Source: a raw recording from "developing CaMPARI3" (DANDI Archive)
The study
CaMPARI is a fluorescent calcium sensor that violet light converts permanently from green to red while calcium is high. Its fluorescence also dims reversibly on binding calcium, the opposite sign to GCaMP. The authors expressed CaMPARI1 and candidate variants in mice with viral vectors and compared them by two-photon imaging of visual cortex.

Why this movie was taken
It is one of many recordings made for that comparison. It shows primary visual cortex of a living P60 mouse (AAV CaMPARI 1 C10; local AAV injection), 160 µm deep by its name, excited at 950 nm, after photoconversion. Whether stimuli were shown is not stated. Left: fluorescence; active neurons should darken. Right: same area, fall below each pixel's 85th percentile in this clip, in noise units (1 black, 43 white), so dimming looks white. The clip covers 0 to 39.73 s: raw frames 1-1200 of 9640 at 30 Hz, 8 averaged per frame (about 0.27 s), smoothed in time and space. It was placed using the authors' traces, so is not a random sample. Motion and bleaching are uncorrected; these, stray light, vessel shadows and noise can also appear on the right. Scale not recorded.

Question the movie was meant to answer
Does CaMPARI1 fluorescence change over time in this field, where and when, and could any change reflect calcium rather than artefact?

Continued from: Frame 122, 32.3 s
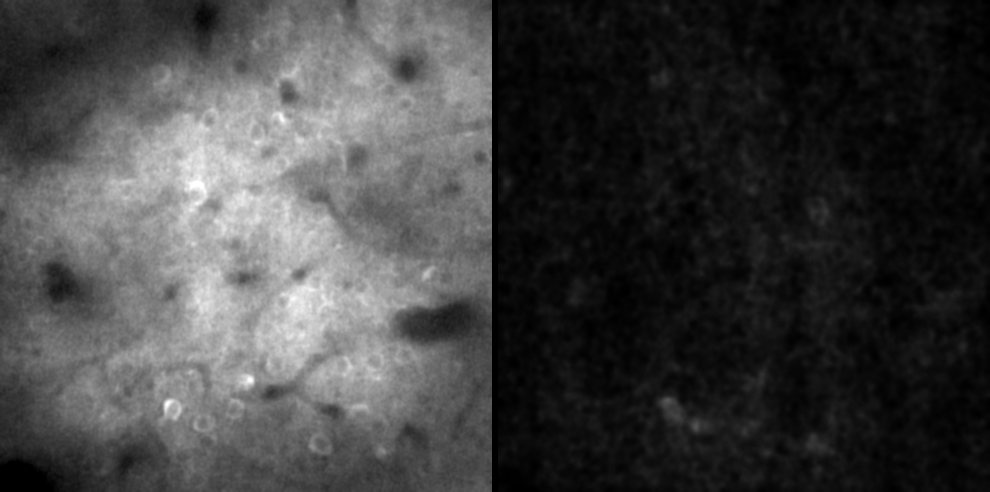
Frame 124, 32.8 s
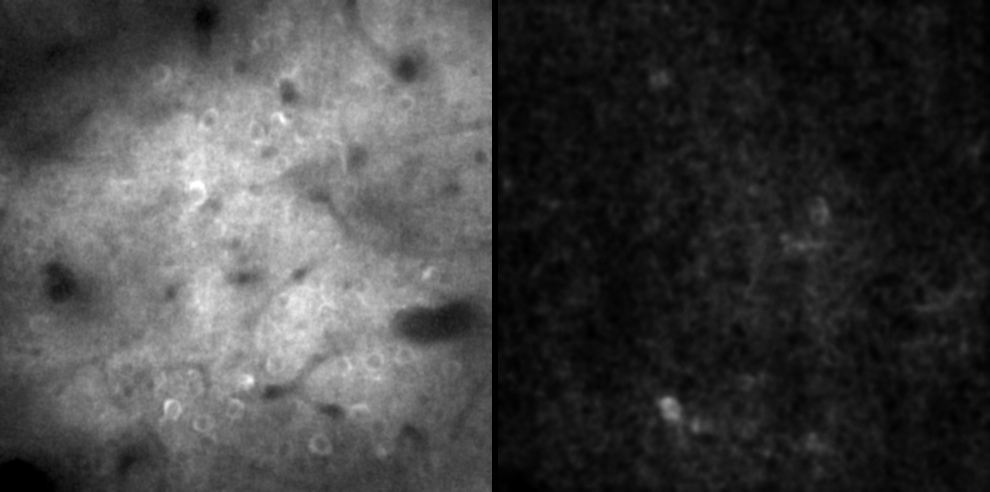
The brightest neuron in the cluster below the vessel fork is losing signal again, now well beyond the shared dimming. Over half a second it goes from about 5% to 11% below its surroundings, and its cytoplasmic rim, closed and bright at 32.3 s, thins in place. Its neighbour, which began dimming with it, gains nothing, so the two separate. Renewed calcium entry in this one neuron would do that; a shift of the plane would be expected to disturb both.

The neuropil falls from about 7% to 10% below its bright level, still in a grainy pattern. The large vessel is widening again, and one of its edges reappears in the dimming map. Blood absorbing more light can now contribute to the shared loss, alongside any calcium in the neuropil.

The ring beside the small central vessel strengthens a little and a short line beneath it becomes clearer, perhaps a cell and a process, while the streak near the compact cell shrinks.

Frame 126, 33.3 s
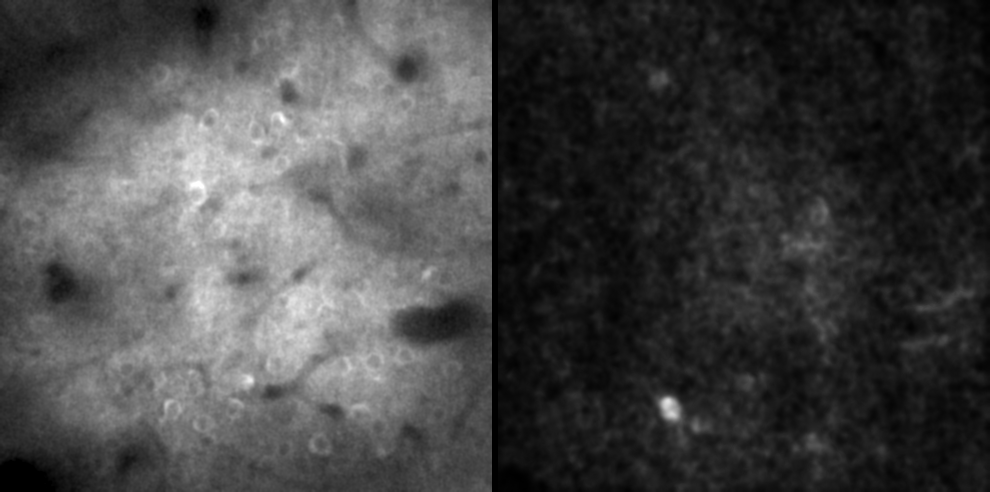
The third shared dimming is now established: the central neuropil loses signal steadily, to about 12% below its bright level, and its grainy patch spreads toward the large vessel. Both of that vessel's edges now show in the dimming map because it has widened again. Extra blood absorbing light would follow this dilation, and calcium in many processes could add to it.

The brightest neuron in the cluster below the vessel fork is by far the most affected cell, about 17% below its surroundings, its rim thin and weak, while its neighbour stays faint. It stands out first in the dimming map, but the neuropil began to fall slightly earlier, and the neuron and vessel are changing nearly in step. As in the second cycle, then, the neuron joins a shared change rather than leading it; what marks it as a calcium candidate is how much further it falls.

The ring and line near the small central vessel persist without strengthening. This argues against a brief transient, though not against a sustained calcium rise.

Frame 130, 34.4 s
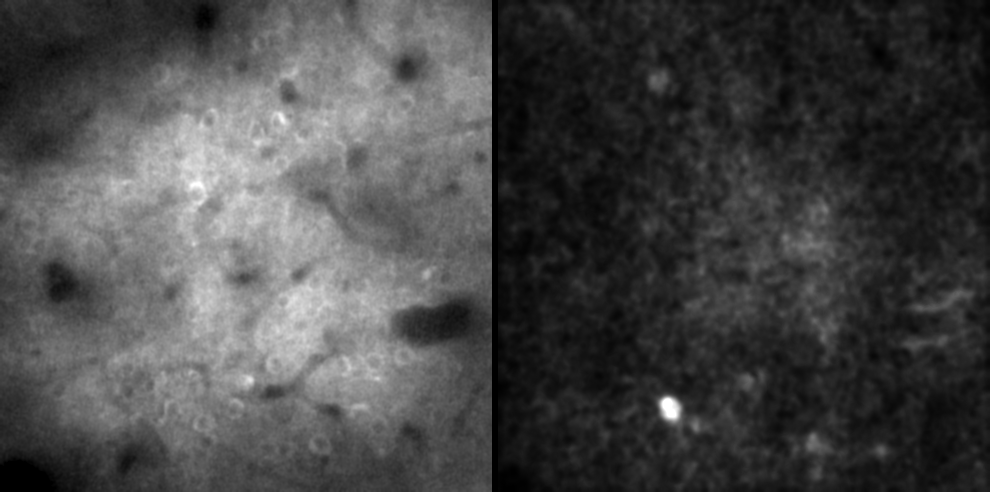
The third dimming is still deepening, mostly in one neuron. The brightest cell in the cluster below the vessel fork nears the top of the dimming map's range, about 24% below its surroundings, and its cytoplasmic rim is hard to separate from the neuropil. Its close neighbour stays faint. Sustained calcium entry could give this continuing fall. The dimming fills the whole cell body because light from the nuclear region includes some from cytoplasm above and below it. Nucleus and rim darken in the same proportion, and the faint outline remains where it was, as expected if the cytoplasm dims in place.

The central neuropil dims further, to about 14%, and the ring and line near the small central vessel blur into its patch. The large vessel reaches its widest by about 33.9 s and then holds, so the shared loss slows with the dilation.

A small cell near the deep margin follows the bright neuron by about half a second, as it also did in the second cycle. Shared input reaching these neurons in turn could cause that repeated order.

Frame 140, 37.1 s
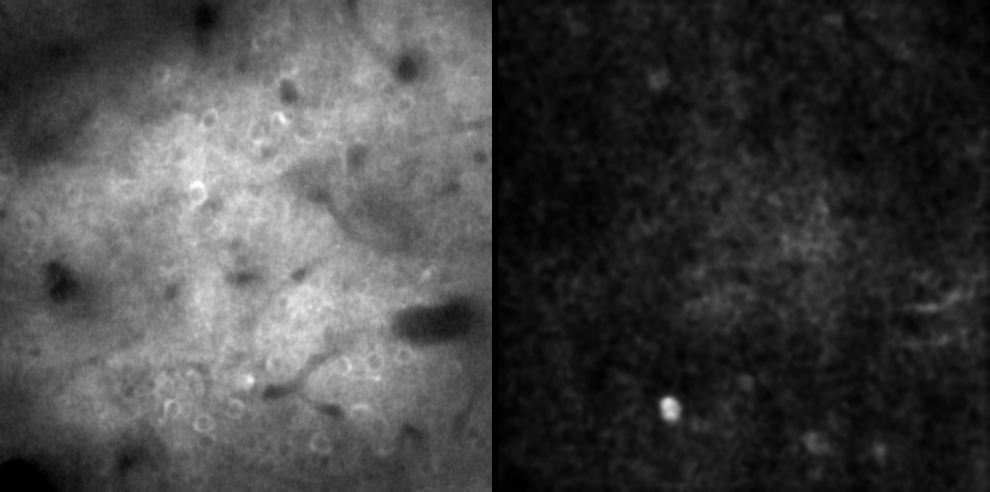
The third dimming holds for about two seconds and then starts to reverse. The brightest neuron in the cluster below the vessel fork stays about 25% below its surroundings until roughly 36 s, its lowest level in the clip, and by 37.1 s its cytoplasmic rim reappears as an open arc in the same place. Sustained firing followed by calcium clearance would produce this plateau and rise.

The compact cell, the two cells near the deep margin, a ring-shaped cell at the shaded upper margin and the central neuropil also recover, mostly after 36.5 s. The upper ring-shaped neuron that opened the first cycle is not among them; it has stayed level with its surroundings throughout this one. A common return of light probably contributes, but the large vessel narrows only slightly and keeps both edges, so its diameter does not set the timing alone.

The bright neuron recovers faster than the tissue: it has regained about a third of its extra loss, the neuropil less than a fifth. Clearance of calcium in that cell explains this difference.

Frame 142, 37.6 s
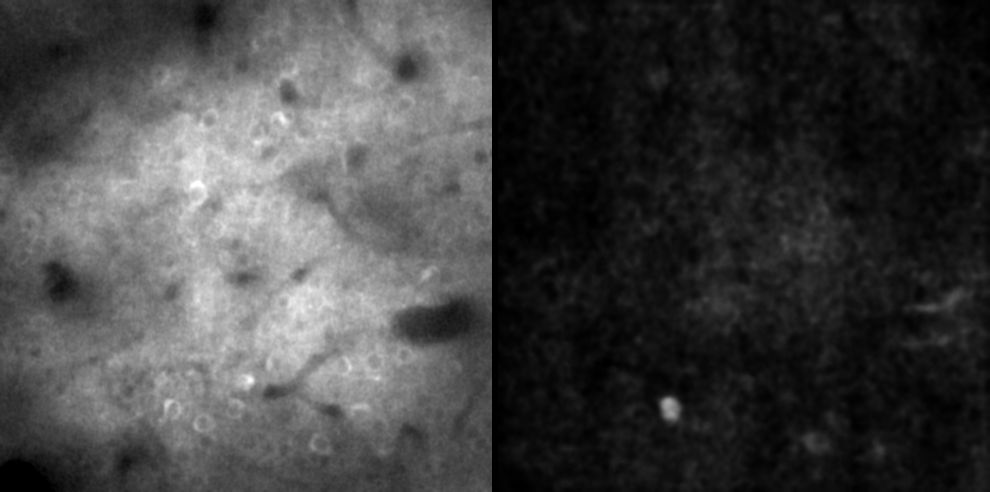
The third dimming is reversing in order: the brightest neuron first, then the neuropil, then the large vessel. Relative to its surroundings the neuron below the vessel fork has regained about half of its extra loss by 37.6 s, and its cytoplasmic rim is more visible. It still looks strong in the dimming map only because it fell so far. The neuropil has recovered about a third. The compact cell almost vanishes from the map, and the two cells near the deep margin and the ring-shaped cell at the upper margin weaken.

The vessel's diameter barely changes while cells and neuropil recover. Calcium being cleared before vessel tone relaxes would produce this order, and in other work blood volume does lag neuronal calcium by less than a second (PMC7556878). Because the neuropil brightens while this vessel stays wide, its recovery does not simply mirror the vessel. Changes in other, unseen vessels could still brighten it, so neuropil calcium is supported but not shown.

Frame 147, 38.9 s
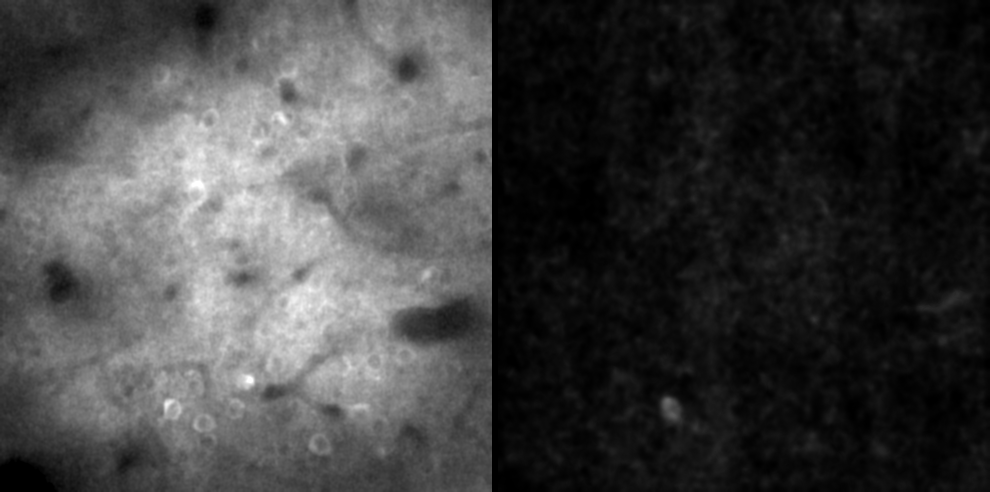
The tissue is completing its third return to baseline, with the brightest neuron in the cluster below the vessel fork now well ahead. It has regained about four fifths of its extra loss and its cytoplasmic rim closes and brightens, whereas the neuropil has recovered about half. It remains the clearest spot in the dimming map because it started from a much deeper loss. The two cells near the deep margin nearly disappear from the map.

The large vessel stays wide until about 38.4 s, then narrows, leaving mainly a trace along one edge. It therefore relaxes after the neurons have begun to recover, as it did in the first cycle.

The bright neuron's outline returns in the same place and form, and rings that never dimmed look as they did before. Calcium leaving the sensor within this cell fits that best. The slower neuropil recovery, moving more nearly with the vessel, is easier to attribute to falling blood volume, with a calcium part still possible.

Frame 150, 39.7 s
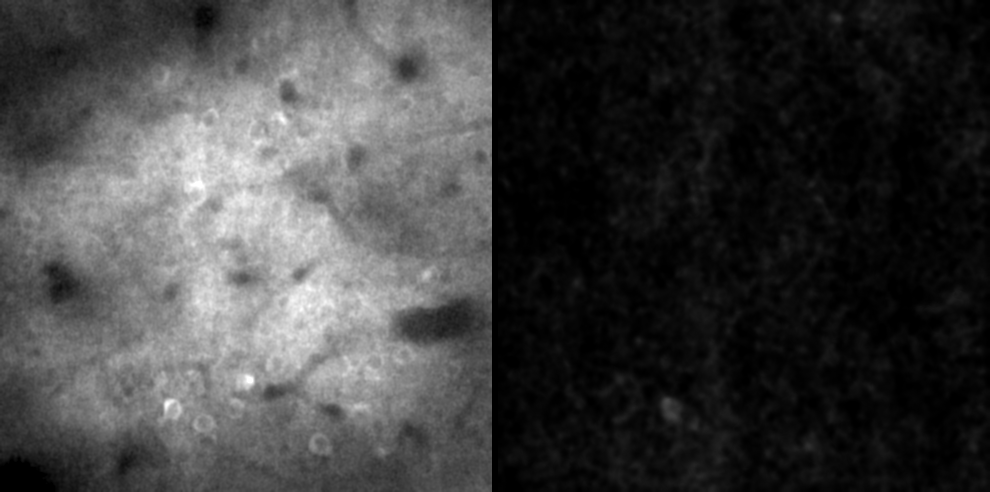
The cortex has largely finished its third recovery. The neuropil sinks into the map's noise, though about 5% of its signal is still missing, and the large vessel has not quite narrowed to its earlier width. The brightest neuron in the cluster below the vessel fork leaves only a faint ring of dimming, its cytoplasmic rim bright and closed. After the second cycle it stayed dim when the vessel and tissue had recovered; here it leads them, so cell and vessel are not locked together.

Over the clip CaMPARI1 fluorescence dimmed and recovered three times, with the deepest points 11 to 13 s apart, and the two full recoveries came within about 2% of the starting brightness, so bleaching is not the main cause. Two processes probably overlap. One is shared: the large vessel dilated by about 12% each time, pushing tissue apart, while the neuropil lost 12 to 15%. The other is selective: different neurons dimmed in place in different cycles while rings beside them did not. Calcium is the better explanation for that part, but without a calcium-insensitive reference it remains unproven.

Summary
CaMPARI1 marks the cytoplasm of cortical neurons as rings and their axons and dendrites as haze; vessels stay dark. Firing should let calcium in and dim the sensor, with recovery as calcium is cleared. The tissue dimmed and recovered three times. A weak shared loss began near 4.5 to 5 s as the large vessel widened slightly; from about 8 s it deepened, the vessel dilated further and several neurons dimmed, most returning by about 18 s. The second cycle began at 19.2 s, was deepest at 22 to 23.7 s and reversed mainly from 24.5 to 26.9 s, leaving the brightest neuron below the vessel fork dimmed longest. The third built from a faint loss after 27.5 s, fell strongly from about 32 s, was deepest near 35.5 s and was largely over by 39.7 s. Each time the vessel widened by about 12% and tissue on its two sides moved apart. Within each cycle only some neurons dimmed beyond their surroundings, and the set differed between cycles.

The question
CaMPARI1 fluorescence does change over time here, reversibly; this part is answered clearly. At 12.0, 22.9 and 35.5 s the central neuropil was 12 to 15% below its bright level. At 18.4 and 26.9 s the field was within about 2% of its starting brightness, which rules out bleaching as the main cause. The shared loss is at least partly a likely artefact: it accompanies vessel dilation, and in other work blood dims two-photon signals from a calcium-insensitive label (PMC12119086). Neuropil calcium may add to it. The selective loss is better explained by calcium. The brightest neuron fell 20 to 26% below its surroundings in place, and the upper ring-shaped neuron dimmed and recovered between 7.5 and 13.6 s while the vessel stayed wide. Nearby rings kept their shape and contrast, and almost no cells brightened, so a shift in depth is not the main cause. Without an inert reference this is a probable, not proven, calcium signal.

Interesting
The deepest points came 11 to 13 s apart, near the roughly 0.1 Hz of spontaneous vasomotion in other work (PMC11023696), but three irregular cycles do not establish a rhythm. In the second and third cycles the neuropil fell about half a second or more before the visible vessel widened, and in the third the neurons recovered before it narrowed, as if activity drove the vessel. Vessels outside the plane could mislead here. A labelled plasma dye, an inert second fluorophore and pupil and body recording would test this.

Different neurons took part in different cycles. The upper ring-shaped neuron and the tapered cell beyond the fork dimmed only in the first, the compact cell most in the first, a small cell near the deep margin mainly in the later two, and the bright neuron in all three. I am moderately confident that this is cell-specific calcium; electrical recording or fast volumetric imaging of those cells would settle it.

The compact cell faded and returned without becoming a ring, so its filled look is a lasting feature. A plane through its cytoplasmic cap, heavy expression or an unhealthy nucleus remain possible; a fine depth stack with a nuclear stain would show which.

